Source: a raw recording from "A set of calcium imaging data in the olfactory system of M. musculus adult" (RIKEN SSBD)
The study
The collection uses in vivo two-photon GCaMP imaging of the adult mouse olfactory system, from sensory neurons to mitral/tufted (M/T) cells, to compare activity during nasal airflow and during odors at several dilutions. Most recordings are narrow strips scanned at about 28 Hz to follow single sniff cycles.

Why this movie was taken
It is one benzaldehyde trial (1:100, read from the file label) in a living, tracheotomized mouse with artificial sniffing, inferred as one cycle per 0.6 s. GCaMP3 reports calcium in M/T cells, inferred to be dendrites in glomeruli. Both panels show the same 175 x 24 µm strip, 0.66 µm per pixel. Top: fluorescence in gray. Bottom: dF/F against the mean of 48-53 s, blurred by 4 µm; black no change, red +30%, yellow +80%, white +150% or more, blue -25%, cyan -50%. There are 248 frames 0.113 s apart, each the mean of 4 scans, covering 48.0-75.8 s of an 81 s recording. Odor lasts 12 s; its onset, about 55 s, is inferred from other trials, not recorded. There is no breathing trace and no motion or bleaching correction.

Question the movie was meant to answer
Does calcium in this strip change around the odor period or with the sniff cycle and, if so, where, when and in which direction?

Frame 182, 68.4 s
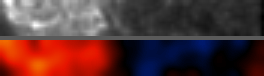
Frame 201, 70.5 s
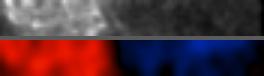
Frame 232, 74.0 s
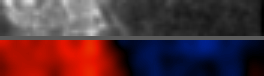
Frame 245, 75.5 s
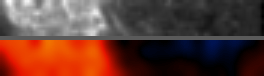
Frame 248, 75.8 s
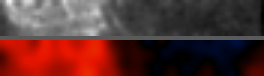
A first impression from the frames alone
The odor-excited territory loses its airflow rhythm for about seven seconds while the glomerulus next door pulses more strongly. Before odor the neighbour swings about 3% either side each sniff. After its response decays it sits about 5-8% below baseline with a swing near 0.3%, until it nears baseline at about 75.5 s. Airflow evidently still drives the adjacent glomerulus, so the silence is local. Airflow responses of that receptor population may share adaptation with its odor response, or inhibition may outlast the odor. If the first is right, prior odor exposure gates mechanically driven input in a glomerulus-specific way.

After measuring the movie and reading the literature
Odor-excited glomerulus briefly loses its airflow rhythm
In four of four trials in one imaged strip of mouse olfactory bulb, the patch that a strong odor had excited stopped pulsing detectably or normally with each artificial sniff for at least seven seconds afterwards, while the glomerulus beside it kept pulsing; the cause was not tested.

First, what could not be tested: no sensory-axon, air-only or second-pulse movie exists here, so no mechanism is shown. All four trials image one territory with one odor at one dilution.

In this strip two neighboring territories pulse with each artificial sniff before odor, about 125-138 degrees apart. Benzaldehyde excites the right one. When it ends, the left rebounds to about 1.5-1.7 times its baseline and the right falls below its own.

The reported silence is real. All 20 non-overlapping pre-odor windows swing 5.8-13.3% of baseline; all 24 windows from 68.6 to 75.8 s swing 0.2-2.4%, in four of four trials. At 69-73 s the expected-phase part is 5% or less of its former size, and variation at any frequency falls about five- to sixfold. The dF/F panel agrees. The left keeps its rhythm, so airflow continued.

Two details need correction. The left swings more only because its baseline is higher; amplitude over mean stays near 8-9%. And normal rhythm does not return with the mean: each trial has a late window matched in mean to a pre-odor one, with a swing 2.4 to 10 times smaller. That is one window per trial; the mean fully returned in only two.

The best reading, about even odds, is fatigue of the excited territory's own input pathway: adapted sensory neurons or depressed terminals. Lasting inhibition of M/T cells is nearly as good. Against my reading, the right followed every sniff until odor ended, and the left, not excited by the odor, also lost most of its rhythm while suppressed, with a changed phase. Suppression can thus reshape this rhythm. Whether the rhythm is mechanical at all is untested: the right's pre-odor and odor phases differ by only 14-22 degrees, so trace benzaldehyde could produce it.

Processing is unlikely to create the effect. Each frame averages four scans over 0.113 s, which shrinks a 1.67 Hz rhythm by only about 6% (calculation) and applies equally before and after odor. The 4-micrometer blur affects only the dF/F panel. Unknown display floor and detector offset change percentages, not the ratio. Depth motion in this single plane is unmeasured, and the excerpt ends at 75.8 s of 81 s, hiding recovery.

The probable source, Iwata and colleagues 2017, was not readable. The nearest opened paper, PMC8474650, shows M/T adaptation to repeated odor pulses; what remains new is loss of the odor-free sniff rhythm confined to one excited territory. This is a robust new case of odor-history suppression, cause open.

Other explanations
1. Lasting inhibition or after-hyperpolarization of the M/T cells (about 0.35). For: R's mean is below baseline; L's rhythm shrinks while L is suppressed; shunting could leave the mean near baseline. Against: mean is back at 1.00-1.06 without a normal rhythm in 2 of 4 trials.
2. The pre-odor rhythm in R is a response to trace benzaldehyde in each sniff, and the odor-sensitive cells are then desensitized (about 0.15, contained in the best reading's 0.5). For: pre-odor and odor phases of R differ by only 14-22 deg, either direction, in all 4 trials. Not testable without clean air before any odor.
3. Inhibition from the rebounding left glomerulus (below 0.10). Against: R's mean recovers while L stays at about 1.5-1.6x; L is at or above baseline late in odor in trial 24 while R pulses fully. R is odor-driven then, so this is weak evidence.
4. Airflow lost or pump stopped (below 0.02): L keeps the rhythm (4 of 4). A flow change that reaches only R's sensory neurons is not excluded.
5. Clipping, focus, bleaching, averaging or indicator insensitivity at low calcium (below 0.05 together). No clipping, small lateral motion, recovering mean and matched-mean pairs. Depth motion could not be measured.

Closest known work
Nearest opened: PMC8474650 (passages). Input and M/T output imaged during 3-s odor pulses 6 s apart; output adapts more than input. Same: odor history weakens M/T responses over seconds. Left as new: loss of the odor-free sniff rhythm, its restriction to the excited territory, and its persistence when mean calcium is back in 2 of 4 trials.
PMC8369031 (passages): review of adaptation in sensory neurons, terminals and M/T cells; passages read describe no post-odor loss of airflow rhythm.
PMC7378796 (passages): sniff-locking of sensory and M/T neurons; passages read do not treat post-odor loss.
PMC3027679 (passages): deodorized nasal airflow synchronizes M/T cells; no odor-history effect in the passages read.
PMC13116878 (passages): airflow-dependent, glomerulus-specific basal activity; minutes, not single sniffs.
PMC6597857 (passages): inhalation-linked M/T responses and suppression, including clean air; no post-odor loss in the passages read.
PMC3610170 (passages): M/T glomerular responses predicted from sniffs, habituation during odor; no offset silence in the passages read.

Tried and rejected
Rejected: clipped or repeated frames, sniff-locked lateral motion (trial 22 only), a sub-region effect, a shift to another frequency, and low mean fluorescence as sole cause (few matched windows). Narrowed: the stronger neighbor is a constant proportion of a raised baseline. Not supported: normal rhythm returning near 75.5 s, although a slow start of recovery is possible. My earlier estimate of five to seven seconds is corrected to at least 7.2 s. The overlapping windows of a check are superseded by the non-overlapping ones of a check. Post-odor L amplitudes from the dF/F panel are not used, because my color inversion covered only part of its range.

